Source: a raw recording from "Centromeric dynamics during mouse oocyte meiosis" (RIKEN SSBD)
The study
A collection of confocal time-lapses of mouse oocytes in meiosis, covering SUMO, PIAS ligases, Sgo2 and PP2A at centromeres, and centromeric cohesion.

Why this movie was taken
It is one of several recordings of oocytes expressing tagged SUMO2 or SUMO3, in conjugatable (gg) or non-conjugatable (ga) form. Going by the folder name, this oocyte expresses SUMO3gg, which can be attached to target proteins. Green is tagged SUMO; magenta is not named for this set but is probably H2B-mCherry, marking chromosomes; overlap looks white. Each frame is a maximum projection of 10 planes 2.7 µm apart, so depth is lost and objects at different heights can appear to overlap. There are 15 frames, about 9.41 min apart, from 0 to 131.7 min; the field is 30 µm (0.085 µm per pixel). The meiotic stage at time 0 is not recorded, and no treatment is stated. This is one of two recordings in the session, probably consecutive parts. Images are smoothed, with one fixed contrast per channel for this movie, so brightness cannot be compared between movies and a weak channel may show mostly background. Bleaching is uncorrected. Whole-field jumps are probably microscope re-centring. The recording was not chosen for its content and may be uneventful.
Question the movie was meant to answer (inferred): where is conjugatable SUMO3 relative to the chromosomes in a meiotic oocyte, and does its distribution change over time?

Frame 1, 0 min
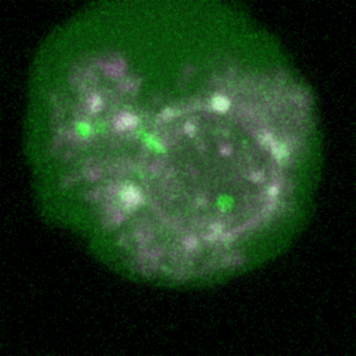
The mouse oocyte is in prophase I with its nucleus, the germinal vesicle, intact. Tagged SUMO3 fills a sharply bounded compartment about 25 µm across, the size of a germinal vesicle rather than a whole oocyte (about 75-80 µm), while the surrounding cytoplasm is nearly empty of signal. SUMO3gg can be joined to lysines on target proteins by E1, Ubc9 and ligases such as PIAS, and removed by SENP proteases, so its pattern reflects conjugates plus free SUMO.

The chromatin, presumably reported by H2B-mCherry, is still diffuse and not condensed into bivalents. Part of it wraps a sphere about 11 µm wide, almost certainly the nucleolus, in a thin, nearly closed rim; much of the rest still spreads beside it, suggesting a configuration between non-surrounded and fully surrounded nucleolus. SUMO3 is concentrated on the brightest chromatin foci, probably chromocenters, where pericentromeric heterochromatin clusters. It also forms a few bodies with little H2B, two round and one rod-shaped, perhaps nuclear bodies or aggregates of overexpressed protein.

In other work, Cdk1 activation ends this arrest, breaking down the envelope and condensing the chromosomes. The recording tests whether SUMO3 stays with heterochromatin and whether its distribution shifts, particularly if meiosis resumes.

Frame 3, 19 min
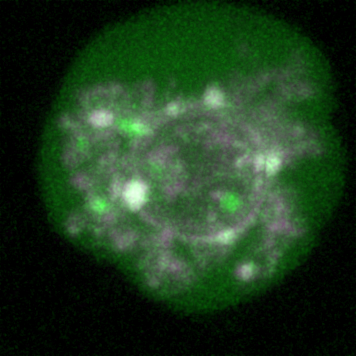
The oocyte is still in prophase I with its nuclear envelope intact: SUMO3 stays inside a sharp boundary with no visible leak into the cytoplasm, and the chromatin rim still outlines the nucleolus at much the same size. Inside, the chromatin is mobile. Regions outside the nucleolus have rearranged into patches with clearer gaps of SUMO3-filled nucleoplasm, and a compact focus now lies apart from the nucleolus. This could be early condensation, but nuclear rotation or vertical movement could also produce it in projection. In other work, cytoplasmic actin and microtubules agitate the oocyte nucleus, which might also explain its changing contour.

SUMO3 stays with the probable chromocenters as they move, and the one beside the nucleolus looks brighter, through compaction or overlap. The H2B-poor rod keeps its place next to a chromocenter, and the round body over the nucleolus persists. The peripheral body has faded to a weak spot near its former place, while another round body has appeared about 5.5 µm away. The H2B-poor bodies can therefore change within about 10 min, although exchange between depths could contribute.

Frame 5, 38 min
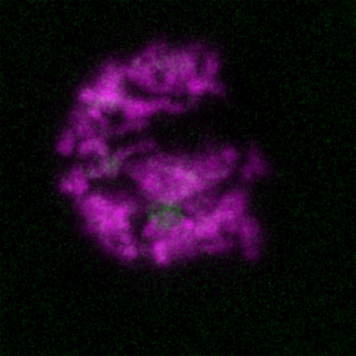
The oocyte has resumed meiosis and undergone germinal vesicle breakdown between 28 and 38 min. Presumably Cdk1 has dismantled the lamina and pores: the sharp SUMO3 compartment is gone, and the cytoplasm has brightened only very slightly. Mixing from a 25 µm nucleus into an oocyte of typical size would dilute free SUMO roughly 25- to 30-fold, enough to explain this.

SUMO3 began changing earlier. By 28 min the nucleoplasmic pool had already fallen by almost half while the boundary still held and the total H2B signal was unchanged, so a shift in depth is an unlikely cause. Leakage through loosening pores is probable, because the mouse oocyte envelope becomes permeable before it visibly breaks down (PMC11503394), although the cytoplasm had not yet measurably brightened. The chromocenter foci dimmed roughly in step with the pool. The H2B-poor bodies disappeared altogether, which suggests that SENP deconjugation or release of SUMO-bound proteins also acted.

Chromatin had formed thick strands by 28 min, supporting early condensation at 19 min, yet still ringed the nucleolus. Now that ring is gone and brighter, compacting chromatin forms an open C about 18 µm across, with individual bivalents unresolved. Weak SUMO3 remains unevenly along most of the chromatin and in a patch about 3 µm wide, possibly a nucleolar remnant.

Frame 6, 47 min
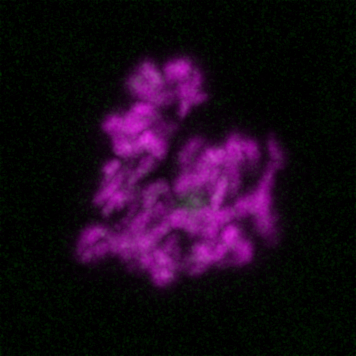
The oocyte is now in early prometaphase I, and its chromatin is resolving into chromosomes. The broad, hazy sheets have become thicker, sharper-edged blocks and rods with clear gaps between them. Some of these are probably bivalents or small groups of them, though projection overlap prevents counting. The set still spans about 18-19 µm, so the change is mainly local compaction, presumably driven by condensin under Cdk1. One arm of the former C has narrowed from about 14 to 9 µm as its chromatin gathered into lobes. In other mouse oocytes, microtubules growing around the chromosomes begin to move them at this stage, but the spindle is unlabelled here.

The H2B-poor SUMO3 patch persists among the chromosomes, but is dimmer. It shifted roughly in step with nearby chromatin, as a trapped nucleolar remnant or SUMO-rich body might. Weak SUMO3 still coats most of the chromatin, hardly less than at 38 min, and follows it unevenly without distinct paired, centromere-like foci. Condensation is therefore advancing while a residual chromosomal SUMO3 pool is retained, with no sign of re-accumulation.

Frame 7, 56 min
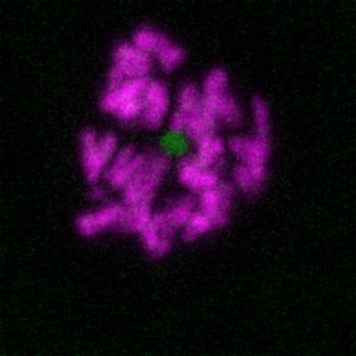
Early prometaphase I continues, with the chromosomes becoming shorter, smoother and better separated. Lobes have resolved into blunt rods and a V-shaped element, probably bivalents or small groups, and a clear cleft now divides two clusters that were nearly touching. The set still spans about 17-19 µm, so local compaction continues, presumably through condensin. Many rods now point toward the central gap, perhaps because microtubules are growing there and arranging chromosomes around them.

SUMO3 now marks a compact, rounded, H2B-free body about 2 µm wide in that gap, much brighter than the hazy patch seen at 47 min. It is probably the same structure: it would have moved about 5 µm, roughly half of it shared with the chromosomes, and come clear of overlying chromatin. In sibling oocytes expressing SUMO3gg or SUMO2gg, nucleolar SUMO likewise gives way after breakdown to a similar patch and compact body, so a condensing nucleolar remnant is plausible. With planes 2.7 µm apart, some of the brightening could come from entering a sampled plane. The chromosomes keep their weak, overall SUMO3 coat at about the level of 47 min, without distinct centromere-like foci.

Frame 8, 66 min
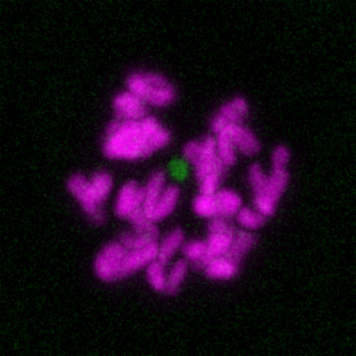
The oocyte is still in prometaphase I, and its chromosomes are separating from one another as they compact. The hazy mass below the SUMO3 body has resolved into two or three short rods joined at one end, and V- or U-shaped elements now stand apart elsewhere. These are probably bivalents or small groups, shortened by condensin, although some still overlap. The set has widened from about 16.5 to 19 µm while keeping its length, giving a rounder, more open arrangement around the central gap. Microtubules growing among the chromosomes could be pushing them outward, as in other mouse oocytes; rotation of the set could also contribute.

The chromosomes have lost about half of the weak SUMO3 they carried at 56 min, while their H2B signal has risen. SENP deconjugation or release of SUMO-bound proteins could cause this; bleaching alone is unlikely, because the nearby SUMO3 body did not dim. That H2B-free body persists in the gap as a stable, compact structure. It is slightly smaller, about 1.7-2 µm, and lagged roughly 1 µm behind the chromosomes' shared shift, so it is probably not firmly attached to them. SUMO3 shows no clear centromere-like foci.

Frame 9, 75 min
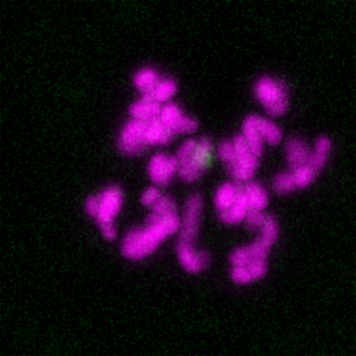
The oocyte remains in prometaphase I, and its chromosomes are being moved individually as well as spread apart. The set has widened from about 19 to 21 µm with little change in length, because chromosomes on one side travelled farther than those opposite. One compact element, probably a bivalent, now stands clear of its former neighbours at the edge. A J-shaped element about 6 µm long has replaced the shorter forked group; it could be a reoriented or stretched bivalent, or two overlapping ones. Growing microtubules and chromosome-bound motors probably drive this, although they are unlabelled and rotation may contribute.

Chromatin also now occupies the central gap in projection, so outward pushing cannot account for every movement. A faint H2B-marked element overlaps the SUMO3 body, which kept roughly its place within the set and nearly all its brightness; it only looks less distinct against the chromatin. Overlap at different depths could mimic contact. Meanwhile the weak SUMO3 coat on the chromosomes has fallen by about another third. SUMO3 still forms no repeated centromere-like foci, so this single overlap is not evidence of centromeric recruitment.

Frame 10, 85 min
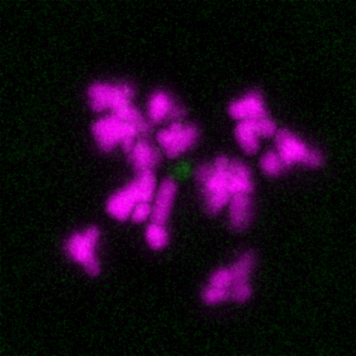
The oocyte is still in prometaphase I, with its chromosomes moving in different directions rather than gathering toward a plate. Two probable bivalents or small groups at the lower edge have moved outward: one has broken away from the central cluster, leaving a gap of about 1.5-2 µm, and the other stands farther from its neighbours. Meanwhile, the element isolated at 75 min now abuts a V-shaped neighbour, so that separation did not last. The J-shaped element has probably straightened into a rod about 6 µm long with a bright terminal knob, plausibly a stretched or reoriented bivalent. Microtubules and motors presumably drive these movements, although depth changes contribute in projection.

The SUMO3 body is again free of H2B, favouring passing contact or overlap over recruitment to chromatin at 75 min. It moved about 2 µm, about 1.5 µm of it beyond the set's shared shift, and its peak has dimmed by about a third; dissolution, bleaching or depth could explain this. The SUMO3 coat on the chromosomes has dwindled further and is now only just above the surroundings. No centromere-like SUMO3 foci have appeared.

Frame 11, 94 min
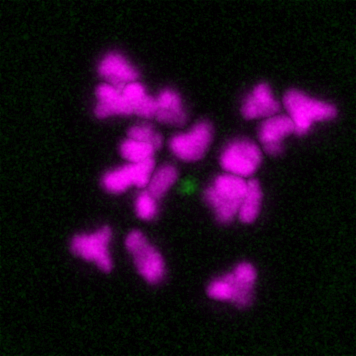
The oocyte continues prometaphase I, with its chromosomes individualising and the set expanding. It has lengthened from about 19 to 21.5 µm, mainly because an element has moved outward beyond the upper-left cluster, while its width grew only slightly. The mass beside the central gap has resolved into a rounded element, a broader block and a parallel rod. Roughly 15-18 elements are now discernible, approaching the 20 bivalents of a mouse oocyte, and several have the compact triangular outlines expected of chiasma-linked homologues. Outward forces from growing microtubules and motors, plus condensin compaction, probably explain this; still no plate is forming.

A separate 5 µm rod now lies where only the terminal knob approached before. That knob may have been another bivalent seen end-on that has tilted, so my single stretched-bivalent reading at 85 min is doubtful; arrival from another depth is also possible.

The SUMO3 body remains H2B-free and is slightly brighter, which argues against steady dissolution or bleaching alone. It moved about 2 µm relative to the set, away from its centre and opposite to the upper chromosomes, so it is probably not bound to them. SUMO3 on the chromosomes has now almost faded out, and no centromere-like foci have appeared.

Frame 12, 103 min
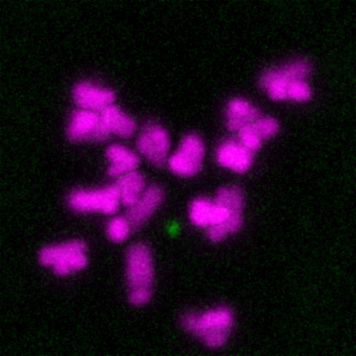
The oocyte remains in prometaphase I, and its chromosomes are still individualising and spreading in different directions rather than aligning. Beyond a shared shift, the uppermost right element moved about 4 µm outward and now stands clear of its neighbours, while the lowest element also moved away, lengthening the set from about 21.5 to 24.5 µm. Not all movement is outward: one probable bivalent left the upper-left cluster and lies nearer the centre. In other mouse oocytes, microtubules first build an apolar, ball-shaped spindle and chromosomes move along its surface before reaching an equatorial belt (PMC12457643); similar forces probably act here, with tilting and depth contributing.

The L-shaped mass on the left has resolved into a rod and a separate element, so the count is now about 17-20, compatible with 20 bivalents.

The SUMO3 body is smaller, about 1.2-1.5 µm, and at least as bright, still H2B-free. It moved nearly 4 µm, about half beyond the shared shift and again away from the centre of the set, so it is drifting outward rather than held by particular chromosomes. SUMO3 on the chromosomes can no longer be told from the surrounding cytoplasm, and centromere-like foci remain undetected.

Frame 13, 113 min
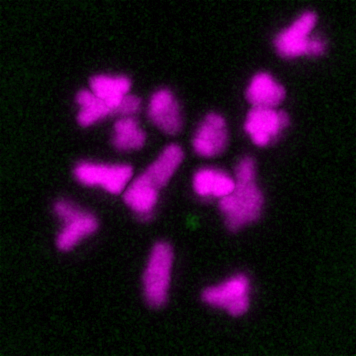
The oocyte is still in prometaphase I. Its chromosomes keep reorienting individually, while the earlier expansion has slowed: beyond a large shared shift, the set has lengthened only slightly, from about 24.5 to 26 µm, and its width is almost unchanged. The uppermost right element moved another 1.5 µm or so outward and now shows two diverging arms, as does the leftmost one, probably bivalents turning. The lower rod moved about 2 µm away from the centre, but the upper-left cluster moved slightly inward. Uncoordinated microtubule and motor forces probably explain this mixture, and no plate is forming.

Separation is also not one-way. Three elements left of the gap now project as one rod about 7 µm long with a bright end, and the upper-right group appears as two stacked elements. Overlap or tilting is likelier than joining.

The H2B-free SUMO3 body is dimmer and hazier again, which suggests its intensity fluctuates, perhaps with depth. It lagged the shared shift by about 1.5 µm, and SUMO3 still forms no centromere-like foci.

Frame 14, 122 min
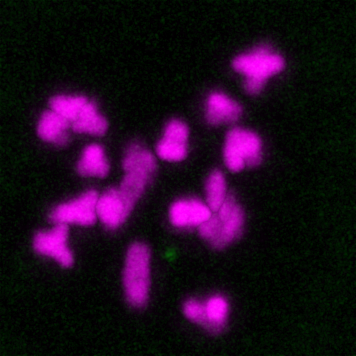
The oocyte is still in prometaphase I, but its chromosomes have stopped spreading and the set has drawn in slightly. Beyond a shared shift of about 3 µm, the uppermost right element and the lower rod each moved inward by 1-2 µm, the rod reversing its earlier outward step, so the set shrank from about 26 × 23 to 24 × 21 µm. Microtubule forces may now be balanced or beginning to gather chromosomes, but rotation could also contribute and no belt or plate is visible.

Individual bivalents continue to turn: the uppermost changes from a V to a T shape, and the lower triangular one now shows two unequal lobes. The stacked upper-right pair has separated, and a narrow rod now stands out from the mass beside the gap, supporting overlap rather than joining. Conversely, an upper element now overlaps the long composite rod.

The H2B-free SUMO3 body is slightly more compact and brighter again, so its intensity still fluctuates. It moved about 1 µm beyond the shared shift and now lies beside the lower rod without touching it. No centromere-like SUMO3 foci have appeared.

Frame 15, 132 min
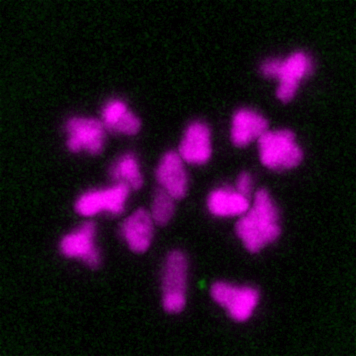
The oocyte is still in prometaphase I, with its set contracting slightly while individual bivalents reorient. Beyond a shared shift of about 2.7 µm, the lowest element moved inward by about 1.4 µm, shortening the set from about 24.5 to 23 µm at nearly constant width. This supports the spread having stopped, but rotation could contribute and no plate or belt has formed. The composite rod has resolved into three elements as its bright end moved away, and the upper-left arc is now a four-lobed element beside a smaller one. Both fit overlapping bivalents turning under microtubule and motor forces.

The H2B-free SUMO3 body is now under 1 µm wide. It moved about 2 µm beyond the shared shift, completing a drift since 85 min from near the centre of the set to about 8 µm away, and lies between the two lower elements without touching either. Roughly 95-105 min after envelope breakdown, no centromere-like SUMO3 foci have appeared. SUMO3 marked probable chromocenters strongly before breakdown and the chromosomes weakly for about an hour afterwards; the chromosomes are now no brighter than the cytoplasm, whose own SUMO3 signal has crept up about twofold since 47 min, perhaps through continued synthesis. Weak centromeric conjugates could be below detection.

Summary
The oocyte leaves prophase I arrest and reaches prometaphase I. At 0-19 min its germinal vesicle is intact: SUMO3 fills the nucleus, concentrating on probable chromocenters and in a few H2B-poor bodies, while a thin chromatin rim encloses the nucleolus. By 28 min chromatin forms thick strands, the bodies are gone and the whole nuclear SUMO3 pool has fallen by almost half, although the boundary still holds. Between 28 and 38 min the envelope breaks down and the remaining free SUMO3 is diluted into the cytoplasm. Cdk1 drives these steps in other oocytes.

From 47 min chromatin compacts, probably through condensin, into rods, V shapes and triangles consistent with bivalents. Weak SUMO3 coats the chromosomes steadily from 38 to 56 min, halves by 66 min and is gone by about 94-103 min. From 66 to 113 min the bivalents separate and spread, the set lengthening to about 26 µm, probably through unlabelled microtubules and motors. It then contracts to about 23 µm by 132 min while bivalents keep turning, without forming a plate. One H2B-free SUMO3 body, compact from 56 min, drifts from the centre of the set to about 8 µm away after 85 min and shrinks below 1 µm.

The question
The movie answers this largely. SUMO3gg distribution clearly changes: at 0-19 min it is nucleoplasmic, enriched on probable chromocenters and in H2B-poor bodies; by 28 min all of these have weakened or gone; from 38 to about 85 min it remains as a faint, fading coat over the chromosomes; and by 103 min only the H2B-free body is distinct. The coat is not H2B signal spilling over, because it vanishes while H2B brightens.

No clear centromere-like foci appear after breakdown. The next recording of apparently the same oocyte shows discrete SUMO3 spots on chromosomes many hours later, so such spots can be detected with this probe, although weak conjugates could be missed here. Centromeres are unlabelled. One oocyte expressing non-conjugatable SUMO3ga also has bright nuclear foci and a weak, fading chromosomal signal after breakdown, so chromatin signal alone cannot be taken as conjugation. Metaphase and anaphase are not covered in this part.

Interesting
1. The nuclear SUMO3 pool almost halved and the H2B-poor bodies vanished before the boundary failed. This could mean the envelope leaks before it breaks, as described in mouse oocytes (PMC11503394), with deconjugation or protein release dissolving the bodies. The SUMO3ga oocyte loses most of its nuclear pool while its nuclear outline remains, which favours leakage. Confidence is high for the drop, since total H2B is unchanged, and moderate for the cause, since the cytoplasm had not measurably brightened. Test with an inert nuclear tracer, faster imaging, and SENP or Cdk1 inhibition.

2. A SUMO3 body persisted without H2B, shrank and moved outward through the chromosomes. Similar shrinking, outward-moving bodies follow nucleolar SUMO in one other SUMO3gg and one SUMO2gg oocyte, while in the SUMO3ga oocyte the nucleolar patch fades within about 20 min. It is probably a nucleolar remnant stabilised by conjugates, though a PML-like body or aggregate remains possible. I am confident it persists from 56 min, and moderately confident of its link to the 38-47 min patch. Test by staining endogenous SUMO2/3 with nucleolar and PML markers, and by imaging more SUMO3ga oocytes.

3. The chromosomes kept SUMO3 for about an hour after breakdown and then lost it, just as they separated. This might mark removal of SUMO from chromosomal proteins, or simply their turnover. Confidence in the loss is high, and in any link to spreading low. Test with SENP inhibition or depletion while tracking bivalents.

4. The chromosome set expanded until about 113 min, then contracted. This could reflect a microtubule ball's outward push giving way to balanced or inward forces. Confidence is moderate for the expansion and low for the contraction, since rotation could mimic it. Test by 3D kinetochore tracking with labelled microtubules and low-dose nocodazole.

